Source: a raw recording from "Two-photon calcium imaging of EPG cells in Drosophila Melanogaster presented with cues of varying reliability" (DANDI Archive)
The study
The authors image EPG neurons, the head-direction (compass) cells of the Drosophila central complex, in head-fixed flies walking on an air-supported ball with visual and/or wind cues. They ask how cue reliability shapes the head-direction signal and how cues are combined and learned.

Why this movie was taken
It is one of many recordings across flies and cue conditions, not chosen for what it shows. Adult female fly 63 (60D05/GCaMP7f) sees a bright stripe rotating in open loop, independent of its turns; stripe speed, direction and position are not in the file. GCaMP7f brightens with calcium, a proxy for activity. The protocerebral bridge runs across the frame; each half maps the full circle of directions. Top: fluorescence, mean of 12 planes. Bottom: rise above each pixel's 20th percentile in the clip; leftover brain movement also shows there. Two volumes are averaged per frame; 138 frames cover 0 to 29.88 s (about 0.22 s each). Rigid in-plane motion correction and smoothing; bleaching uncorrected; scale not recorded; picture rotated, possibly mirrored. Recorded ball heading: almost constant from 0 to 11 s, then turning, reaching -509 degrees at 23 s and -510 at 27 s, with brief reversals.

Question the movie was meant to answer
How is EPG activity distributed along the bridge, and does it change over time while the stripe rotates and the fly is still or turning?

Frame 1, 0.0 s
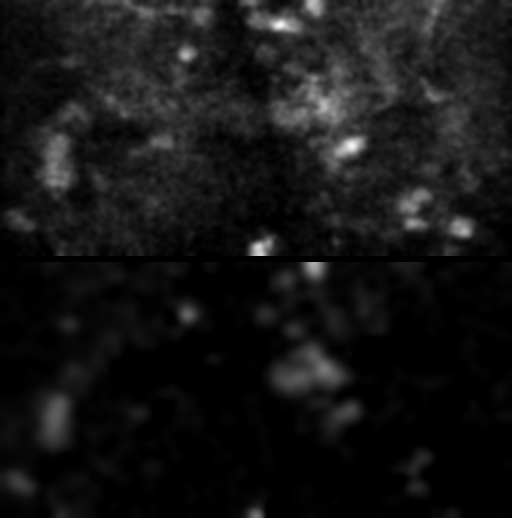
The EPG neurons, the fly's compass cells, are holding two patches of raised activity along the protocerebral bridge, one in each half. Each EPG neuron has dendrites in one wedge of the ellipsoid body and sends an axon to one bridge glomerulus. From other work, local recurrent excitation and broad inhibition, partly through the Δ7 neurons of the bridge, keep a single bump on this ring. Because each half of the bridge maps the full circle, the bump appears there twice. Turning signals carried by PEN neurons shift it, and visual inputs through ring neurons tie it to landmarks.

Here GCaMP7f is raised at the outer end of one half and in a broad cluster near the midline of the other, with little rise in the glomeruli between. That roughly full-half spacing is what one heading represented twice would give. The small bright spots outside the arch are probably cell bodies or other non-bridge structures; several are bright in raw fluorescence but barely raised, so they say little about heading.

The fly's recorded heading is almost constant now while the stripe rotates independently. The test is whether the bump stays put, follows the stripe, or moves once the fly turns.

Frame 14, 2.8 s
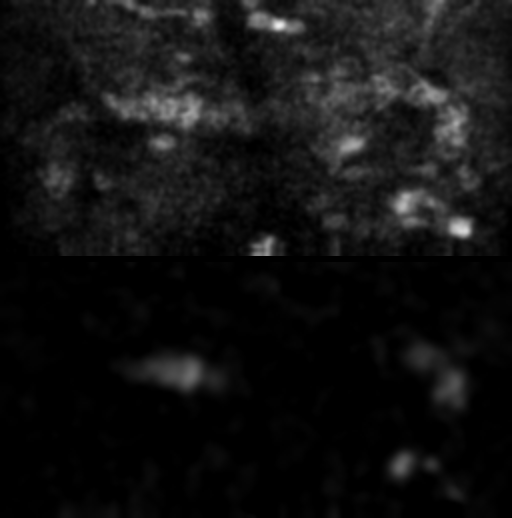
The compass has re-formed its bump at a new position, roughly half a circle away, although the fly's recorded heading is constant. The EPG activity at the outer end of one half and near the midline of the other fades from about 0.7 s and is lowest near 1.7 s, the inner copy drifting slightly outward as it weakens. A new pair then grows from about 2.0 s, now in the middle-to-inner part of the first half and at the outer part of the second. Both copies are displaced together, as expected for one represented direction changing.

Fading and regrowth, without a clear peak passing through the glomeruli between, looks more like a jump than a smooth rotation, though slow calcium decay and weak activity could hide a quick sweep. With no recorded turning, PEN turning input is a less likely cause; the rotating stripe, acting through ring neurons, may have pulled the bump, but spontaneous drift remains possible. Without stripe position I cannot separate these.

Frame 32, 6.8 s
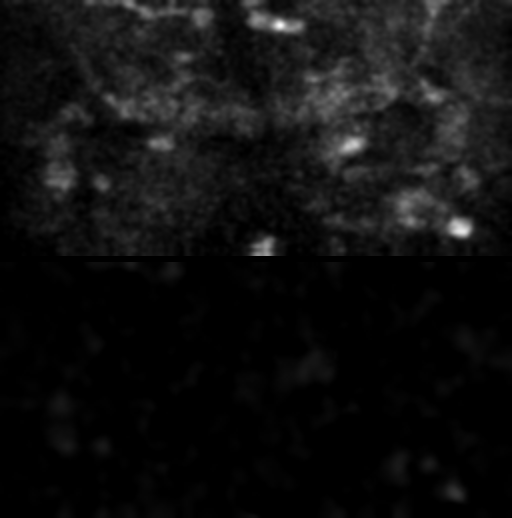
The EPG bump now travels through the bridge while the recorded heading stays constant: it glides through neighbouring glomeruli, then steps abruptly. GCaMP7f activity peaks around 3.7 s. The copy in the second half moves inward, its outermost patch fading by 4.1 s; its peak then hops from the middle to the inner bridge between about 4.2 and 4.6 s, with both places active at 4.4 s. The other copy shifts outward, weak and spread at first, and gathers at the outer end by about 5.5 s. Both move the same way along the arch, as expected for one represented direction rotating. By 6.1 s the bump has slowed and dimmed, and by 6.8 s it is nearly gone.

The bump thus returns to roughly its 0 s position and fades there again. Repeated, ordered motion without turning favours the stripe, acting through ring neurons, over random drift. The earlier "jump" may have been the same rotation wrapping around the ring while weak. The fading perhaps marks stripe positions that drive the compass poorly. Renewed growth at the 2.8 s position would support this.

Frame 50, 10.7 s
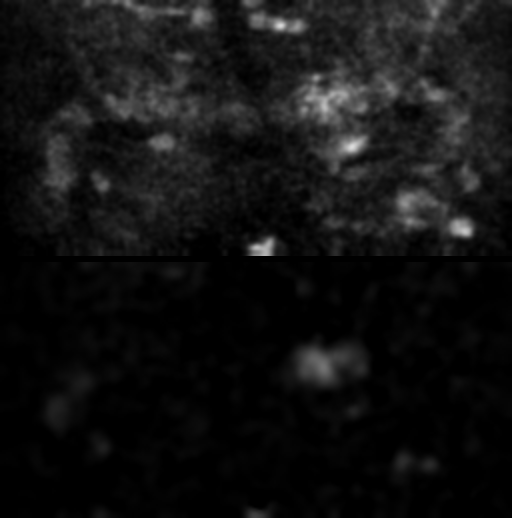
The EPG compass repeats its earlier cycle, which strengthens the case for rotating visual drive. Near-silent at 7.0–7.4 s, it regrows its bump by 8.1 s in the middle-to-inner part of the first half and the outermost part of the second, as it did from 2.0 s. GCaMP7f activity peaks near 9.6 s. The second-half copy moves inward through neighbouring glomeruli, then steps into the inner bridge between about 10.1 and 10.4 s, as abruptly as before. The other copy creeps outward, then gives way to weak activity at the outer end.

Peak and step each come about 5.9 s after their counterparts at 3.7 and 4.3 s. Such regularity with almost constant heading is hard to get from drift, and probably reflects the stripe's rotation period acting through ring neurons; one full circle per cycle would be about 61 degrees per second. The dim phase recurs too, so the stripe perhaps passes out of view or through a weakly coupled sector; stripe position would test this.

One structure off the bridge brightens near both peaks, but that is too little to assign it to EPG neurons.

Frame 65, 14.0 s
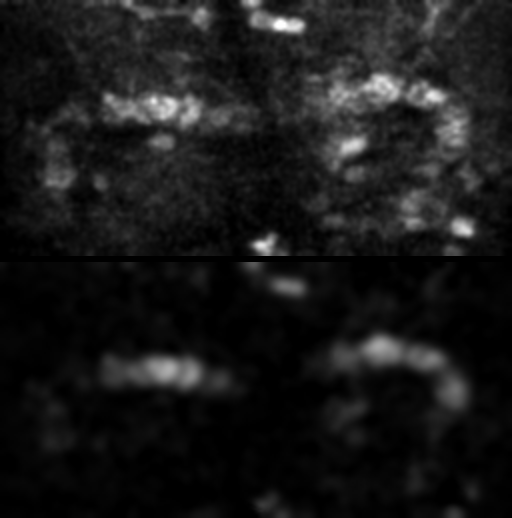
The EPG bump breaks its cycle as the fly begins to move, around 11 s. At the matching phase earlier it dimmed to near silence; now it strengthens in place, at the outer end of the first half and the inner part of the second, until about 12.2 s, while heading swings out by only about 20 degrees. In other flies EPG bump amplitude rises with angular velocity [PMC5440168], so movement probably adds drive here.

From 12.6 s faint activity appears across the wrap-around point, at the first half's inner end and the second half's outermost part, as if the forward cycle were about to continue. Instead both copies move mainly backward. The second-half copy spreads outward, reaching the middle and outer glomeruli by 14.0 s. The first-half copy shifts inward through weakly active glomeruli, with that half faintly active throughout at 13.5 s, and concentrates in the middle-to-inner part, so the shift is partly a crossfade.

PEN turning input could start this reversal, as sustained turning begins near 13 s. But heading changes by only about 75 degrees from 12 to 14 s while the bump moves nearly half the ring, and regrowth at 2.0 and 8.1 s predicts stripe-driven activity here near 14 s. The stripe is therefore probably recapturing the bump, and the wide second-half activity perhaps reflects both inputs competing.

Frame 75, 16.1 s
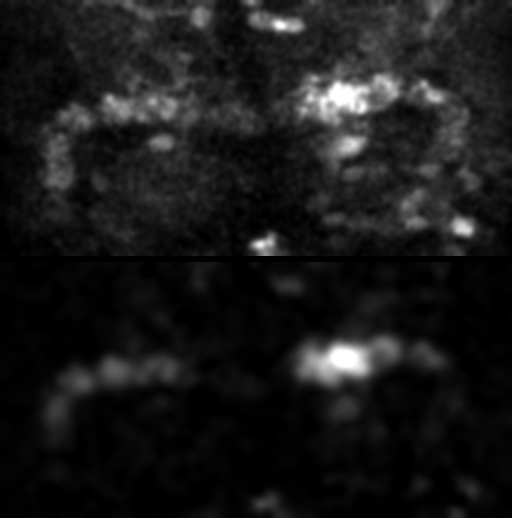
The EPG compass settles back onto its earlier cycle, so its break from it was temporary. From 14.0 to 15.5 s activity sharpens and strengthens in the middle-to-inner part of the first half and the middle of the second. The extra activity in the second half fades, first at its inner side, then at its outermost end. This fits competing bumps resolving into one, probably through recurrent excitation and shared inhibition.

Then the bump moves quickly. The inner side of the second-half copy starts to brighten by 15.7 s, and by 16.1 s its peak is in the inner bridge, while the first-half copy weakens and spreads toward its outer end. The direction matches the earlier stripe-like rotation, and reverses the travel just before although the fly keeps turning the same way. Peak and step fall within about 0.2 s of the 15.5 and 16.1 s expected from the 5.9 s period, supporting visual recapture. The step lasts about 0.5 s, no faster than in both still-fly cycles, so PEN input is not needed to explain it. The two copies' unequal strength is unexplained.

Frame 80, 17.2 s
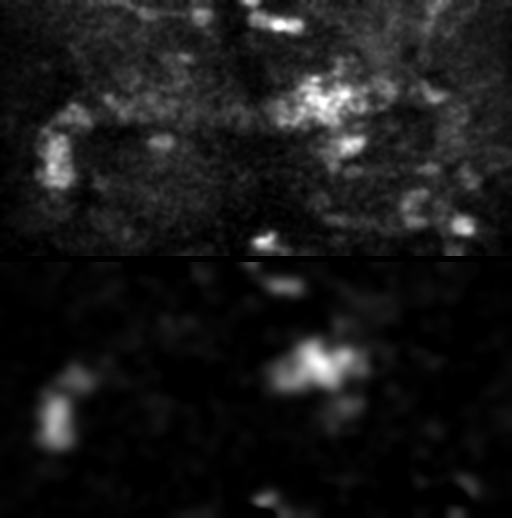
The EPG bump keeps rotating, now gliding smoothly after the abrupt step near 16 s. In the second half, GCaMP7f activity drains from the middle and outer glomeruli by about 16.6 s, then its peak edges inward and the glomerulus nearest the midline joins in. In the first half, the weak, spread-out activity fades from its inner side while the outer end grows, dominating by 16.6 s and still strengthening at 17.2 s. Both copies travel the same way along the arch, so the ring still represents one changing direction.

The two copies also become less unequal, so the imbalance at 16.1 s was probably partly transitional, with one copy spread between old and new positions.

This arrangement comes about 11.8 s, or two 5.9 s cycles, after its counterpart near 5.5 s, which supports stripe drive. The fly is still turning, but the cycle keeps its still-fly timing, so turning does not visibly set the pace. The still fly's bump dimmed next, so dimming near 18–18.6 s would favour a purely visual cause, while persistence would suggest that movement helps sustain it, as around 12 s.

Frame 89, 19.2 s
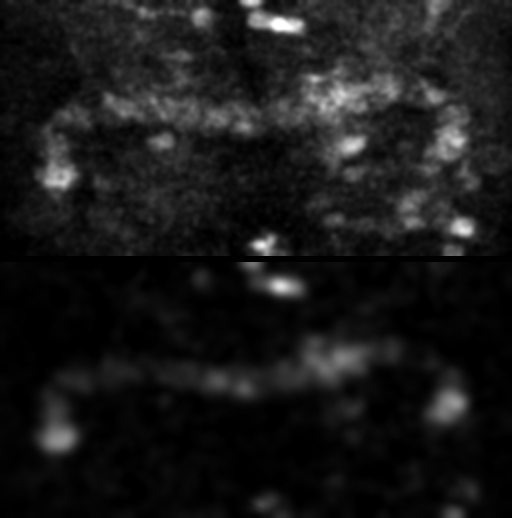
The EPG bump crosses the bridge's wrap-around point without going silent. Up to 17.9 s both copies hold, with the first-half copy concentrating at its outermost end while the second-half copy loses its outer flank. From 18.3 s weak activity appears at the inner end of the first half and the outermost end of the second, while the old peaks persist. By 19.2 s the old peaks have dimmed and the second half's outermost glomeruli are clearly active.

The outer and inner ends of each half represent neighbouring headings, so this is probably one widened bump straddling the seam. That supports reading the 2.0 s "jump" as wrapping. However, the second-half copy's outer flank revives by 18.8 s and faint activity spans the first half, so the signal is also less focused.

The predicted dimming is only partial and late, and new activity begins about 1.5 s before the 19.8 s expected from the stripe cycle. Yet heading changes by less than 15 degrees from 17 to 19 s, so ongoing turning is unlikely to sustain the bump here. A state outlasting the earlier turns, or movement without net turning, more likely keeps EPG neurons active.

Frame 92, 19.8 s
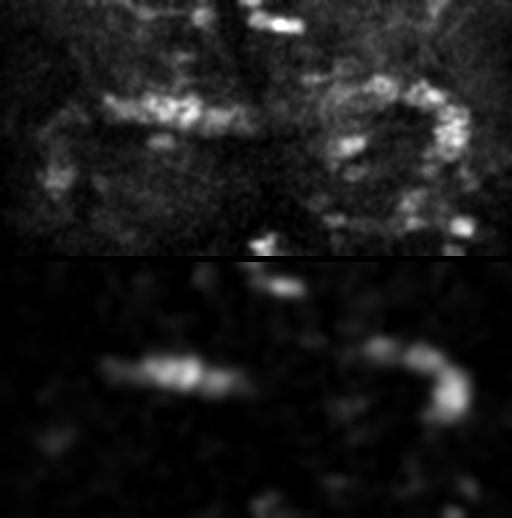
The EPG compass finishes crossing the seam, and one bump wins. At 19.4 s the second half's inner cluster has largely faded, while the first half's outer end, next to the seam, is still active and then dims by 19.6 s. Meanwhile, activity at the first half's inner end strengthens and its peak shifts outward to the middle-to-inner part by 19.8 s; the second-half copy brightens from the outermost glomeruli inward to the middle. Both copies keep the earlier direction of travel.

The old activity is lost within about 0.6 s despite slow calcium decay. This is probably competition, with recurrent excitation building the new bump while shared inhibition, partly through Δ7 neurons, silences the old one. The faint bridge-wide activity disappears too.

The position matches the 2.8 and 8.1 s arrangement, but the bump is already strong at 19.8 s, when the stripe cycle predicts only regrowth. Turning, through PEN input or movement drive, may have advanced it. A peak before the predicted 21.2 s would support that.

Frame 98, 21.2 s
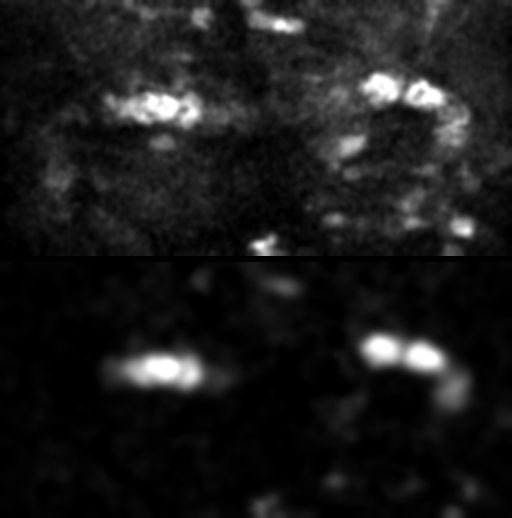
The EPG compass now concentrates its activity into one strong, narrower bump that keeps its direction of travel. In the second half, the outermost glomeruli dim steadily while the two middle ones brighten and become dominant by about 20.5 s. In the first half, activity drains from the inner end and the peak edges outward. With the seam crossed and the competing bump gone, recurrent excitation can probably build this one while shared inhibition trims its trailing side.

GCaMP7f activity levels off at 21.2 s, rather than peaking early. That matches the peak predicted by the 5.9 s cycle and weakens my suggestion that turning had advanced the whole cycle, although the fly now turns at about 60–85 degrees per second. The stripe more likely sets the timing, while a more active state keeps the bump alive through its usual dim phase, when the fly hardly turned.

One structure near the midline, outside the bridge, dims alongside the seam-side glomeruli while the bump grows, so it may be a cell body of EPG neurons tuned to those headings.

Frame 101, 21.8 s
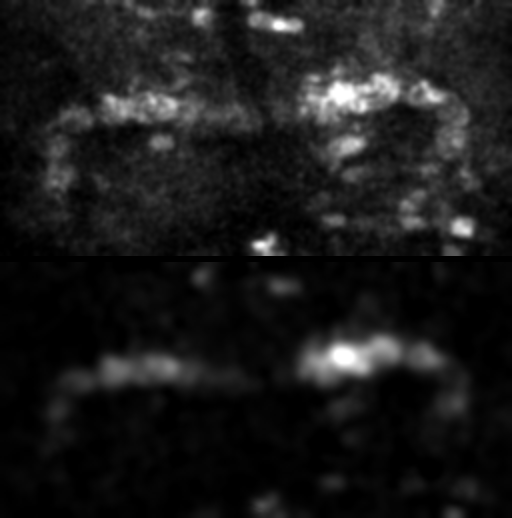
The EPG bump peaks on the predicted schedule, then steps abruptly onward. GCaMP7f activity holds until 21.4 s. In the second half, glomeruli on the inner side begin to brighten by 21.6 s and hold the peak by 21.8 s, while the two middle ones dim. Over the last 0.2 s the first-half copy weakens sharply and spreads faintly to the outer end, with a trace toward the midline too.

This closely repeats the step at 16.1 s, including the unequal copies, about 5.8 s later. The repetition suggests that stripe position largely sets the timing. It also supports the imbalance being transitional, with the first-half copy spread between old and new headings while inhibition is perhaps briefly less focused.

The abruptness is not a product of turning: the handover from middle to inner glomeruli was at least as fast in both still-fly cycles, about 0.4 s near 4.3 and 10.2 s. It recurs at the same place on the bridge, so a sharp change of visual drive or a position the network crosses easily is more likely. The first half's outer end should take over next.

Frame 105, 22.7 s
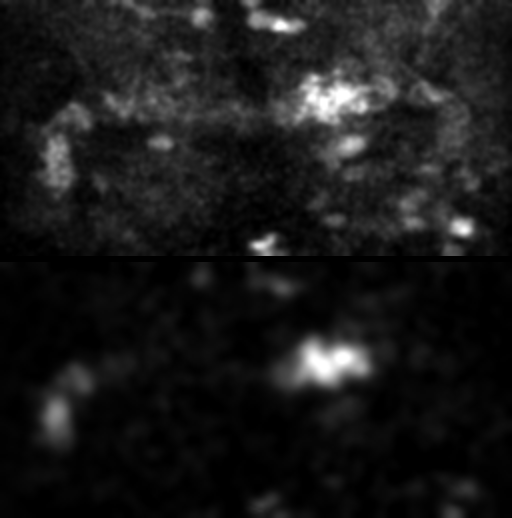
The EPG bump completes its handover and settles into two compact copies, with the first half's outer end taking over as expected. In that half, GCaMP7f activity drains from the middle glomeruli by about 22.2 s while the outer end strengthens through 22.7 s. In the second half, the middle and outer glomeruli fall quiet by about 22.5 s; the inner pair then shares the peak, and activity begins to spread toward the midline. Both copies still travel the same way, now as a glide after the step. Shared inhibition probably clears the trailing side.

This repeats the sequence near 16.6–17.2 s roughly one cycle later, again supporting stripe timing. However, the first-half copy remains much dimmer even though it is now compact, so the imbalance is not just transitional, as I suggested. The glomeruli it has just crossed, between the middle and the outer end, have stayed dim on every passage, so uneven labelling or optical sampling probably contributes.

The fly is turning fast here, at 60–80 degrees per second. If turning itself sustained the bump, dimming should return at the next seam crossing should the fly stop.

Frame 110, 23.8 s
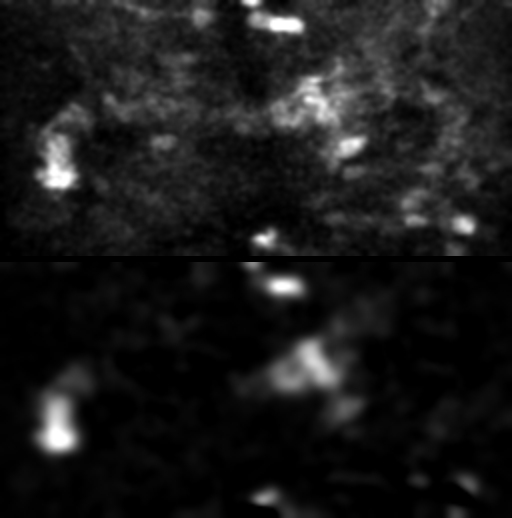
The EPG bump takes one more step toward the seam, then nearly stalls. In the second half, GCaMP7f activity leaves the outer glomerulus of the inner pair by 23.3 s while the glomerulus nearest the midline joins in. In the first half, the peak shifts to the outermost end and strengthens until about 23.6 s. After that both copies hold position, with the second-half copy slowly dimming.

The slowing coincides with the fly ending its fast turn near 23 s and starting to turn back. But the bump also held here one cycle earlier, up to 17.9 s, and around 6 s in the still fly, so stripe position explains the pause at least as well as a change in PEN drive. Dimming of only one copy is not yet the predicted fade.

The first-half copy is now the brighter one, so an overall labelling difference between halves cannot explain the imbalance; differences among glomeruli might. The off-bridge structure near the midline brightens as the bump nears the seam, supporting an EPG cell body, although leftover brain movement may contribute.

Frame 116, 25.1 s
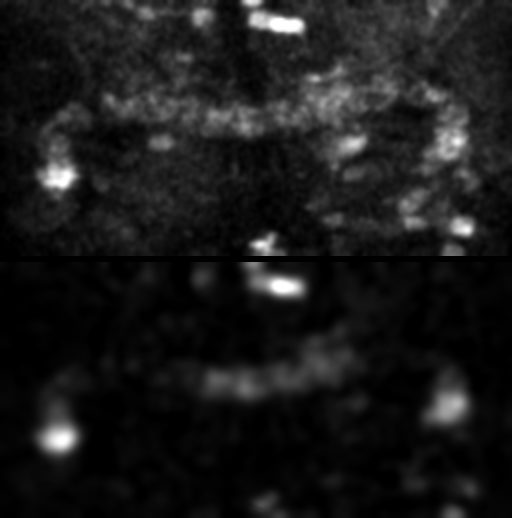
The EPG compass crosses the seam again with its activity sustained, rather than showing the near-silence I predicted if turning sustained it. From about 24.2 s, GCaMP7f activity appears at the inner end of the first half and the outermost part of the second, strengthening most in the latter by 25.1 s. Meanwhile the second half's inner cluster fades steadily. The first half's outer copy contracts to its outermost end, which stays bright. These active ends represent neighbouring headings, so one widened bump probably straddles the seam, shifting by crossfade.

The new activity starts about 5.9 s after its counterpart at 18.3 s, again fitting stripe timing. The fly has turned back slowly, by about 55 degrees since 23 s, against the direction of its earlier turning, yet the crossing keeps its direction and time. So neither fast turning nor one turn direction is needed for the early start or the persistence, as around 18 s. A lasting movement-related or aroused state might explain both. If the cycle holds, the second half's outermost copy should take over soon.

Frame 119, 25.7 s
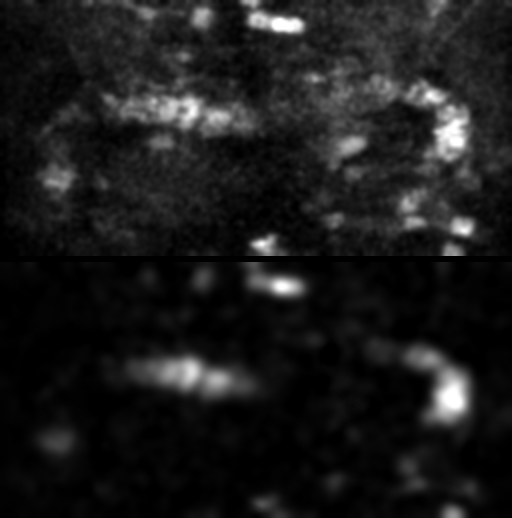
The EPG compass completes its seam crossing, and the newer activity takes over as expected. In the second half, the last inner-bridge activity is nearly gone by 25.3 s, while the outermost glomeruli strengthen and begin recruiting their inner neighbours. In the first half, the outermost copy fades steadily, leaving only a trace at 25.7 s. Activity near that half's inner end brightens and extends outward, moving its peak into the middle-to-inner part. Both copies keep the same direction of travel, and the loss on one side as the other grows again suggests recurrent excitation competing through shared inhibition.

This repeats the 19.2–19.8 s takeover about 5.9 s later. The fly was turning at about 70 degrees per second then and has an almost constant heading now, so stripe input probably sets the timing and net turning is not needed for this fast crossing. The bump is also already strong where the earlier still fly's was only regrowing, consistent with a lasting aroused state.

The next peak should come near 27.1 s, followed by another abrupt step into the inner bridge.

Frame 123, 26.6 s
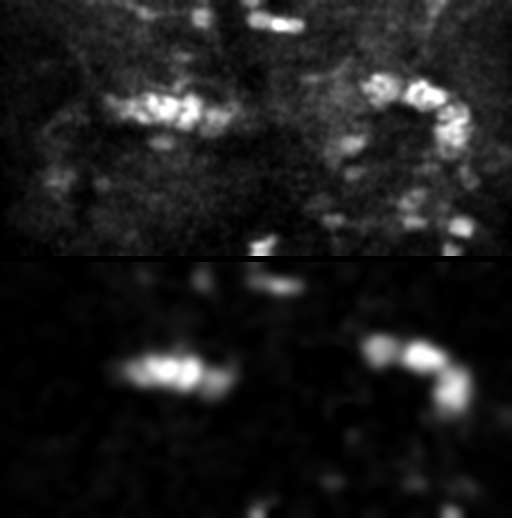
The EPG bump glides away from the seam by recruiting neurons ahead of it before those behind have fallen silent. In the second half, the outermost glomeruli dim gradually from about 26.2 s while their two inner neighbours brighten in turn, the nearer one taking the peak by about 26.6 s. In the first half, the last activity at the outer end disappears by about 26.2–26.4 s, the inner end weakens, and the peak moves outward. Both copies keep the same direction of travel and remain well matched in strength. Recurrent excitation is probably building the leading side while shared inhibition clears the trailing side, which still spans about three glomeruli in the second half.

This handover comes about 6 s after its counterpart near 20.5 s. Heading was constant until 26 s, and the fly is only now resuming its turn, so the motion again follows stripe timing rather than the turn. The off-bridge structure near the midline dims as seam-side activity leaves, as before, modestly strengthening the case that it is an EPG cell body. Further trimming should precede the expected 27.1 s peak.

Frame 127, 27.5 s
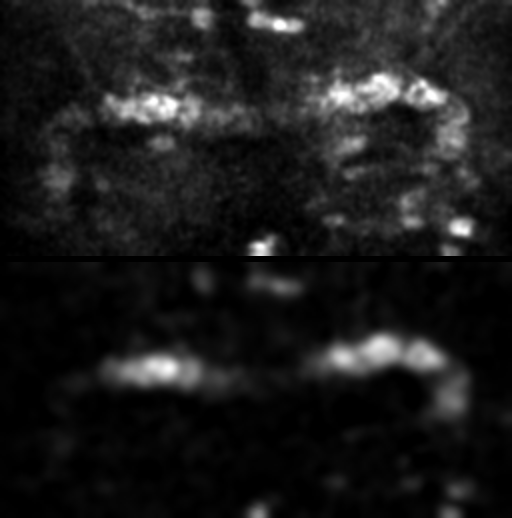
The EPG bump reaches its predicted peak, then begins another abrupt step inward. Through 27.3 s GCaMP7f activity drains from the second half's outermost glomeruli and concentrates in the middle pair, strongest at about 27.0–27.3 s, while the first-half copy trims its midline side. By 27.5 s, one frame later, the next inner glomerulus in the second half lights up and the middle pair dims. The first-half copy weakens too, with faint activity toward the midline and the outer end, so shared inhibition is perhaps briefly less focused.

This inner glomerulus switches on about 5.9 s after its counterpart at 21.6 s, again pointing to stripe timing. The fly turned by about 58 degrees between 26 and 27 s, so this step cannot by itself exclude a contribution from turning. But similar abrupt steps occurred at the same place near 4.3 and 10.2 s with constant heading. A fast change in stripe drive, or a network that snaps between positions, therefore remains the more plausible cause. The inner bridge should take the peak next.

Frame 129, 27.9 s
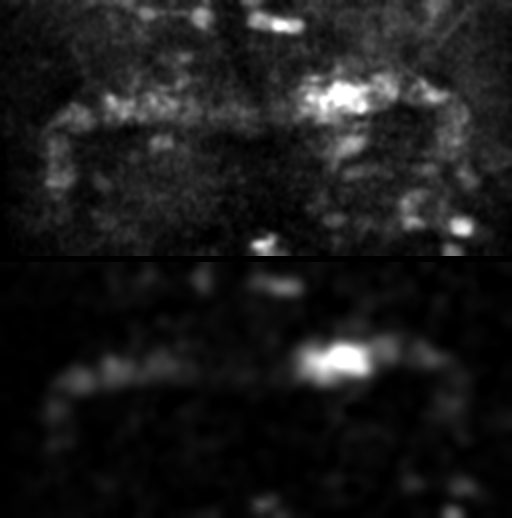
The EPG bump completes its step, and the inner bridge takes the peak as expected. In the second half, the newly lit inner glomerulus dominates by 27.7 s, and its neighbour toward the midline shares the peak by 27.9 s. The middle pair loses most of its signal within about 0.6 s, and the outer glomeruli go with it. Because GCaMP7f decays slowly, those EPG neurons probably stopped firing almost at once, as expected if a strong new bump recruits shared inhibition through Δ7 neurons.

The first-half copy also shifts outward but stays weak, spread from the middle glomeruli to the outer end with no clear peak. This strong inequality has now followed the same step near 16, 22 and 28 s, and a fainter version followed it in the still fly near 4.6 and 10.7 s. That argues against turn-related asymmetry between halves; the glomeruli this copy must cross have been dim on every passage, so differences among glomeruli remain more likely. The repeat about 6 s after the last again fits stripe timing. The first half's outer end should gather activity next, near 28.5 s.

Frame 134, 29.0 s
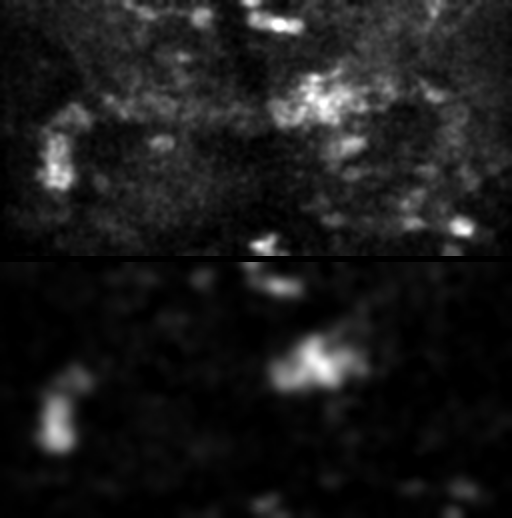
The EPG bump gathers into two compact copies and glides toward the seam, with the first half's outer end taking over as expected near 28.5 s. In that half, the weak, spread-out activity drains from the middle glomeruli by about 28.6 s, while the outer end becomes dominant from 28.4 s and strengthens through 29.0 s. In the second half, the middle and outer glomeruli fall silent by 28.4 s. The inner pair then shares the peak, its outer member fades, and the glomerulus nearest the midline joins. Shared inhibition probably clears the trailing side as recurrent excitation builds the leading one.

This repeats 22.2–23.1 s about 5.9 s later, again fitting stripe timing. The copies become more equal as the first brightens and the second dims, so their imbalance depends on bump position, favouring differences among glomeruli over fixed labelling of one half.

Each cycle pairs an abrupt step with a slower glide; perhaps ring-neuron inputs anchor some headings more strongly than others. The next crossing, expected near 30.1 s, falls just after the recording.

